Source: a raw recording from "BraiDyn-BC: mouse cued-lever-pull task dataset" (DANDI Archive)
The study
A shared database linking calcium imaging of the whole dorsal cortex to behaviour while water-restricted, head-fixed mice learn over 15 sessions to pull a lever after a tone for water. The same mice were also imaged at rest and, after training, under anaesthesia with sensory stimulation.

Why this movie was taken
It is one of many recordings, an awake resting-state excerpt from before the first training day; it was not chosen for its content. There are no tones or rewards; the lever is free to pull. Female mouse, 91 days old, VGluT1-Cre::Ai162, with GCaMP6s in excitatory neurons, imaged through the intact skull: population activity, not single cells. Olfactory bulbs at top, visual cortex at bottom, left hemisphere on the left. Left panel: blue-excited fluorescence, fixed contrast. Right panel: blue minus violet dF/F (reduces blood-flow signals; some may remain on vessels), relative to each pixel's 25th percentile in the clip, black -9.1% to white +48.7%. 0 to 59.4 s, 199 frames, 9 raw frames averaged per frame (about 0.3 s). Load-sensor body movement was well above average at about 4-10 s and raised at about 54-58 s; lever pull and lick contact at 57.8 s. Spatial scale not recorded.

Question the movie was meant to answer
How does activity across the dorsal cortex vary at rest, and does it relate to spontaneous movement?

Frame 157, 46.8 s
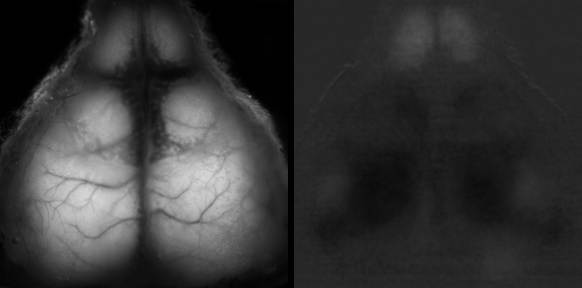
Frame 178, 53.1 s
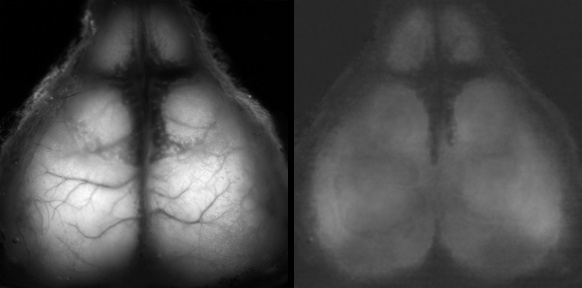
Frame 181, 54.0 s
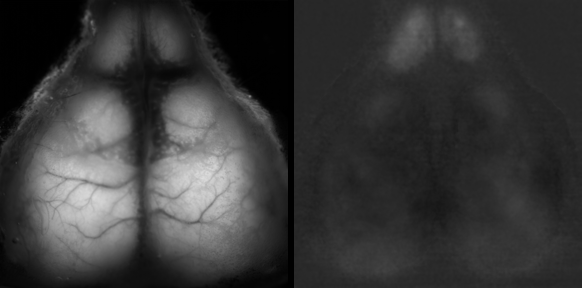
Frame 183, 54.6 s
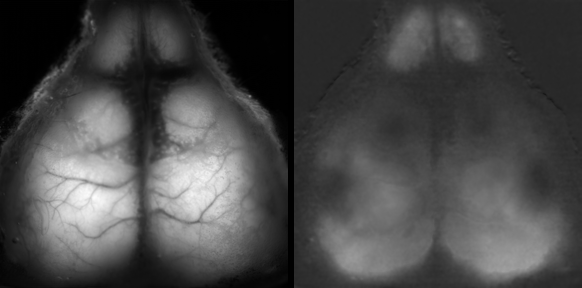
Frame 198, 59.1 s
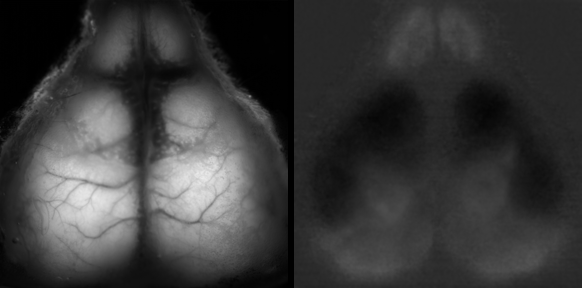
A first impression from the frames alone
The same parcels appear with opposite sign: whisker loop up and limb-trunk down, then the reverse. Seen: at 47.4 s paired barrel and medial frontal foci are bright while discrete limb-trunk patches are dark. At 57.6 s, during the second movement bout, much the same barrel and medial frontal foci are dark while limb-trunk and visual cortex are raised. A weaker version of the first polarity appears at 43.5 s, and the second is emerging at 54.6 s. The notes describe each pattern but not the sign reversal. Inference: one push-pull mode may run both ways, with rest favouring the whisker loop and body movement favouring limb and visual cortex. Known from other mice and cited in the notes: running depolarises limb sensorimotor cortex and hyperpolarises barrel cortex. What looks new is the opposite polarity at rest. Alternatives are opposed sensory inputs (whisking versus limb touch) or a brightness-dependent correction error.

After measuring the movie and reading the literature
Whisker and limb cortex swap brightness; mostly ordinary
In one mouse, a pattern of brain-surface activity seen late in a movement bout (limb and visual areas bright, whisker areas dark) appeared almost perfectly inverted for about half a second at rest, but this was one event, such inversions were no more frequent than ordinary fluctuation would give, and the two groups of areas usually rose and fell together.

Two tests the claim needs could not be run: face and paw video, and registration in other mice. A third, an excess of inverted frames at rest, came out against it.

The observation holds. At 47.4 s presumed barrel and medial frontal foci are bright over dark limb-trunk and visual cortex; at 57.6 s the picture is inverted. The maps correlate at -0.90, and 89% of the parcel dark in the first is bright in the second. The relative sign persists in uncorrected fluorescence, but in the limb areas at about half size or less, and barrel cortex at 57.6 s is then below its median rather than dark. The full first polarity is one two-frame event. The 43.5 s frame is not an example, because limb cortex is above baseline. Barrel cortex brightens at the peak of both bouts and dips only late in them or afterwards, so 'movement darkens the whisker loop' is too simple.

Does one push-pull mode favour the whisker loop at rest? Mostly not in this clip. The bout-2 contrast map overlaps the first resting component at 0.93, though bout 1 and the uncorrected maps fit less well. Any such axis has two ends. Inverted frames numbered 5 of 135 at rest against 4.0 expected from phase-randomised data, a test that detects four injected events but not two. Whisker and limb areas correlated positively at rest (+0.55), and limb cortex was clearly lowered at only 1 of 13 resting whisker-frontal peaks. A whisking bout at 47.4 s is a natural but untested cause.

Two later task sessions of the same mouse speak partly the other way. Whisker-minus-limb contrast fell with body movement (r = -0.75 and -0.74), limb cortex was low at 5 of 9 and 7 of 12 whisker-frontal peaks, and first-polarity frames modestly exceeded the surrogate in one signal each. In the later session 7 of 8 such events touched the 1.5 s before a pull; in the earlier, 3 of 7. Both absolute polarities occurred in only one of the five other movies. Limb activity subsiding between pulls would explain this. No other mouse clearly repeats it: one of three is partial by eye.

The source paper's passages do not describe it; Fig. 7 plots pull-aligned maps that may contain a pre-pull form. The nearest paper opened, PMC5883328, already reports limb cortex rising and barrel cortex falling with running, which implies relative reversal on stopping. What remains is a calcium example, in one mouse, of both ends with matching borders. Ten searches cannot exclude a precedent. Real, but ordinary.

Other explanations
1. Opposed sensory inputs: whisking or facial movement at 47.4 s, limb movement later. About 45% as the cause of these events, compatible with the above. For: discrete barrel plus medial frontal foci, which also appear without limb darkening (12 of 13 rest peaks). Against: does not by itself explain limb dimming. The necessary test, whisker and paw video, cannot be run here.
2. Active push-pull. About 10%. For: r = -0.90 between two selected frames; modest excess in task movies. Against: positive rest correlation, no rest excess, 1 of 13 peaks. The -0.90 was picked by the reader: in corrected data 0.04% of resting frame pairs are as opposite, but each resting frame's best opposite partner is already at a median of -0.75.
3. Correction error or blood flow as the whole cause. About 10%. For: implied violet falls in limb and visual and rises in barrel around f189-193, enlarging the contrast; regression with all-clip slopes removes or flips limb and visual at f193. Against: sign survives in uncorrected blue and with rest-fitted slopes.
4. Stillness or preparation before a pull. About 25% for the same-mouse task movies. For: rec_16131120, 11 of 16 frames (7 of 8 events) fall in the 1.5 s before a pull, no circular shift as high; uncorrected 12 of 14 (7 of 7 events). Against: only 6 of 11 pulls preceded; rec_16131115 weak (5 of 11 frames, p = 0.18; uncorrected 3 of 4, p = 0.053; 3 of 12 pulls). Does not fit 47.4 s, 10 s before the only pull. Limb activity subsiding between pulls would do the same.

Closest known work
PMC5883328 (opened, passages), nearest: wide-field voltage imaging; running correlates positively with limb sensorimotor cortex and negatively with barrel cortex and LM, V1 weakly positive. Same parcels and signs with movement. A signed correlation already implies relative reversal when the mouse stops. Left over here: single frames in calcium showing both ends with near-identical borders, in one mouse.
PMC10592480 (opened, passages): wide-field calcium; bilateral resting activity strongest in anterior lateral frontal, lateral somatosensory and visual cortex, changing with locomotion. Uses correlation states, not inverted maps.
PMC11209646 (opened, passages): pupil-linked voltage map, positive over medial limb to visual cortex, slightly negative in lateral motor cortex; its haemodynamic map is positive in barrel cortex, unlike here.
PMC10120783 (opened, passages): locomotion activation, S1 largest in steady walk; no inverse rest map in passages read.
PMC7026117 (opened, passages): spontaneous barrel and limb motifs, in anaesthesia and quiet wakefulness; no reversal against movement in passages read.
PMC5328594 (opened, passages): spontaneous mesoscale motifs; no barrel-limb inversion in passages read.
PMC10097678 and PMC4451462 (not opened, abstracts only): limb proprioception; movement-related modulation of motor cortex.

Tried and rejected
Could processing make it? The 25th-percentile baseline and contrast choice define 'dark', so values were re-referenced to medians; subtraction enlarges the contrast but the relative sign survives without it. Nine-frame averaging (0.3 s) could merge sequential barrel and limb events into one frame, and a 59 s excerpt with two bouts cannot give a rate; raw frames were not available, so neither is tested. Spatial contrast maps have their mean removed, which forces negative values; hence the absolute ROI counts.
No repeated frames. Left panel unsaturated at f159 and f193, 0.4% at f187, 2% at f21, so uncorrected bout peaks are slightly clipped. All-clip violet slopes are negative in barrel, limb and visual cortex because movement drives both channels; I discounted them for rest-fitted slopes, a judgement. Circular shift of limb against barrel-frontal expects 14.9 coincidences against 5 observed: opposite signs are rarer than for unrelated areas. Uncorrected rest counts are 3 or 2 with slightly different medians, against about 4 expected. Pre-pull minus pull maps match f159/f193 at 0.54/-0.47 in rec_16131120 but 0.26/-0.05 in rec_16131115. 43.5 s as the first polarity rejected in absolute terms.

